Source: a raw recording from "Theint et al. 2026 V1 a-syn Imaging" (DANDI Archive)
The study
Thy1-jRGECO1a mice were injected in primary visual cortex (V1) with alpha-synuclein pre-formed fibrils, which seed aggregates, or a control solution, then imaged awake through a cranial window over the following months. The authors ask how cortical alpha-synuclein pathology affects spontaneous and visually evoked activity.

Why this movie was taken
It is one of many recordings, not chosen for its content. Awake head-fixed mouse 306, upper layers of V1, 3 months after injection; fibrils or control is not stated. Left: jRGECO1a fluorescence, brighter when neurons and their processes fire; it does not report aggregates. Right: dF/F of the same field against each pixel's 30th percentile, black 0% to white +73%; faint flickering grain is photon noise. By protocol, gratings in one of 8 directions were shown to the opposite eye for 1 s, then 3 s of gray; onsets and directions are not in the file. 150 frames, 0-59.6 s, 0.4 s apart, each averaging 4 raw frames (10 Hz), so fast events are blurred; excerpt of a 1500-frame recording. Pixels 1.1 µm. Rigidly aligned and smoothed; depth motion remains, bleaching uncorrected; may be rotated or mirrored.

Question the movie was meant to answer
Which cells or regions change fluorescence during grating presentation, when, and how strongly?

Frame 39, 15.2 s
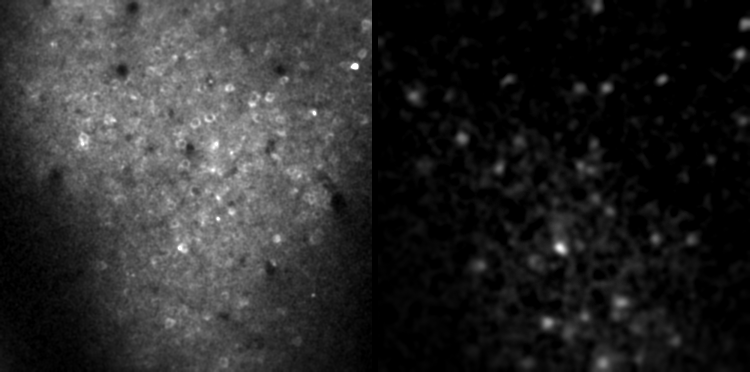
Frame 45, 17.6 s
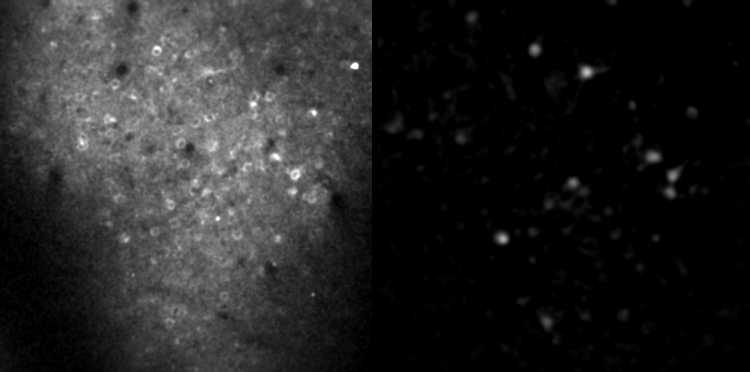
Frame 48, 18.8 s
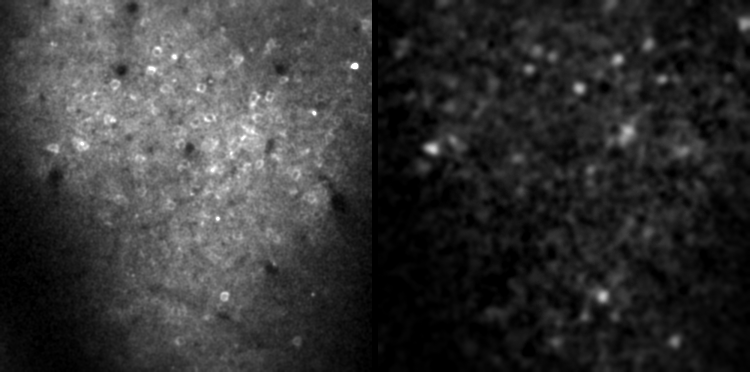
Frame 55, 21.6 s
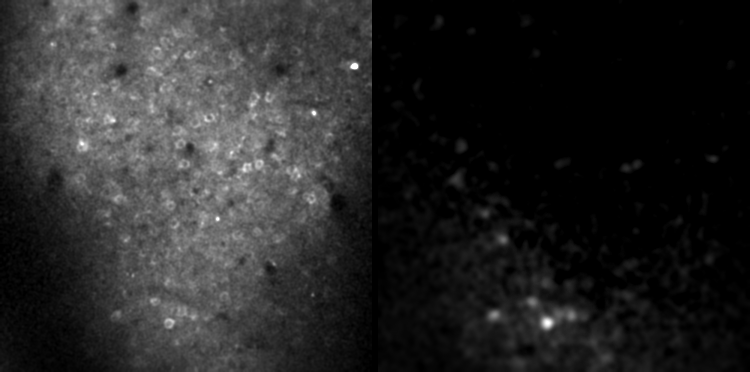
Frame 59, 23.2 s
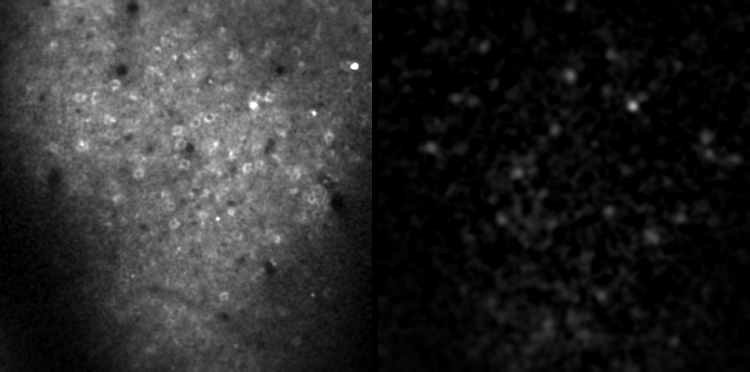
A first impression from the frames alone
The same cell pattern seems to appear after both movement episodes. The 13.6-15.2 s and 38.4-40.0 s frames resemble each other more than either resembles most gray-period bursts. The upper soma next to the process-bearing cell is raised in both. So, apparently at matching places, are the lower soma that peaks at 15.2 s, the central soma that later flares at 40.0 s, a cell toward the lateral side and a lower spot. Both episodes also show a dim upper field over raised central and lower tissue. They follow the only two periods the notes mark as disturbed by movement (12.8-13.6 s and 36.8-38.0 s). One reading is a movement- or arousal-driven ensemble, known from other work in awake mouse V1. The other is that both movements displaced the tissue to a similar depth, so a different set of cells came into the plane. Either reading changes how the gray-period bursts should be interpreted, and the notes treat these as unrelated staggered firing.

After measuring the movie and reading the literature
Similar, not identical, V1 firing after two movements
After both of the two clear movements in one minute of recording, partly the same visual cortex cells lit up (8 shared, about 3 expected by chance), and a tissue shift is an unlikely cause, but a larger movement in front of a black screen raised only 1 of those 8 cells.

The test that matters most came out against a general movement-driven ensemble. Another clip shows exactly the same field before a black screen, with a larger movement, and there only 1 of the 8 shared cells rose, which is chance level. No running, pupil or eye record exists, so the cause is untested.

What is seen is narrower. Image texture outside active cells picks out two clear movements, at 13.2 s and 38.0 s. The activity after both is alike: correlation 0.46, against a median of -0.07 and a 99th percentile of 0.34 for separated windows. Taking one gray window per 4-s cycle, this pair ranks first of 91, and stays first at two other phases. In windows clear of the movement frames the value drops to 0.34-0.39 but remains high. It is not one pattern replayed: 26 and 22 of 172 ROIs are active and 8 are shared, about 3 expected. Only 3 of the 8 are silent outside the episodes. Of four named cells, two recur clearly, one is weak and one fails.

Gratings are the obvious rival. Population similarity recovers a 4.0-s rhythm in 3 of 3 grating clips and 0 of 3 black-screen clips, so many repeats in this movie are stimulus responses. The trials at the two movements evoke different responses, however (r=0.19), and five trials resembling the second one are not followed by the pattern.

A shared depth shift is unlikely, though without a z-stack it is not measured directly. The two movements distort background texture in unrelated ways (r about 0.05), and the signature fades within one to three frames. In the five cells displayed, somata brighten while neighbours keep their shape. Against this, a weak trace of the second displacement returns at frame 38, which lies inside the first episode.

Averaging four raw frames could blur the movement frames but not the later windows; the excerpt limits the count to two events. Part of the pattern begins before the marked second movement, and five milder disturbances are not followed by it.

My best reading, at about 0.45, is ordinary behavioural-state modulation during viewing; chance recurrence stands at about 0.33. Pakan and colleagues (PMC5030095) report locomotion responses in V1 that are commoner during gratings than in darkness. Little beyond a two-event instance is left as new. The source paper could not be opened. The remaining 900 raw frames would be the next test.

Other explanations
1. Chance recurrence, noticed after the fact: about 0.33. For: 2 events, 1 clip, same-field test failed (1 of 8), similarity in other movies mixed. Against: rank 1 of 91 independent-cycle pairs, at the two movements picked by an independent texture measure.

2. Same grating direction or delayed grating response, trials near 13.2 and 37.2 s (6 x 4 s apart): about 0.12. Against: on-responses correlate only 0.19, whereas the 37.2-s trial matches five others at 0.36-0.56, and these do not match 13.2 s (-0.01 to 0.16) and are not followed by the pattern. Directions are inferred, not recorded.

3. Both movements shifted tissue to the same depth: about 0.07. Against: the f34 and f95-96 background residuals are unrelated (r about 0.05); f96 resembles the big black-screen shift (0.275) and f34 a different event there (0.18); the signatures fade within 1-3 frames; shared rises 15 of 172 (6.6 expected) versus shared falls 1 (0.09 expected). The fall count is too small to weigh. For: weak loading on the second displacement at f38 (z 4.9) and f97 (z 6.3), and a texture dip at f38. Background residuals are also alike (0.21-0.25), though grating repeats give 0.26. No z-stack exists, so depth is not measured directly.

4. Processing artefact or haemodynamics: about 0.03. The 30th-percentile dF/F panel was not used; traces were recomputed from the left panel with local background removed. Four-frame averaging can blur f34 and f96 and mix movement into a neighbouring frame, but the likeness remains in f36-40 versus f98-102. Rigid alignment cannot remove depth motion or raise single somata by 50%. Excerpting cannot create the pattern, but 60 s of 150 s limits the events to two.

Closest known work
Nearest opened: PMC5030095 (Pakan 2016). Same: V1 excitatory L2/3 calcium signals rise with locomotion, in 47% of cells during gratings and 28% in darkness. Differs: running measured, GCaMP6f, many animals. Left as new here: only that the cell set after two movements in this clip partly repeats, which is an instance, not a principle.
PMC5289925 (Ranson 2017, opened): cell-specific locomotion modulation, stable over 14 days. Same: cells recur with movement. Differs: measured running, long term.
PMC7318612 (Ryan 2020, opened): z-motion during locomotion in V1 mimics activity in boutons. Same: the depth concern tested here. Differs: synapses, reference volume.
Not opened (abstracts only): PMC8376248, recurring V1 ensembles, not tied to movement there; PMC10506534, saccade-responsive cells, an alternative trigger; PMC12119086, haemodynamic occlusion in two-photon imaging.

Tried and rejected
Bright static spots as a depth proxy failed: centroids unstable. Global-mean periodicity gave 4.7 s instead of the 4.0-s stimulus rhythm. Background residual likeness seemed to favour shared depth until grating repeats matched it; replaced by displacement templates. My first reading that two member cells also rose in the black-screen clip was corrected: (317,207) is not among the 8 shared ROIs, and the proper count is 1 of 8. The lower spot was rejected as a member. Not possible: raw whole-pixel shifts, z-stack, behaviour traces, the other 900 raw frames.

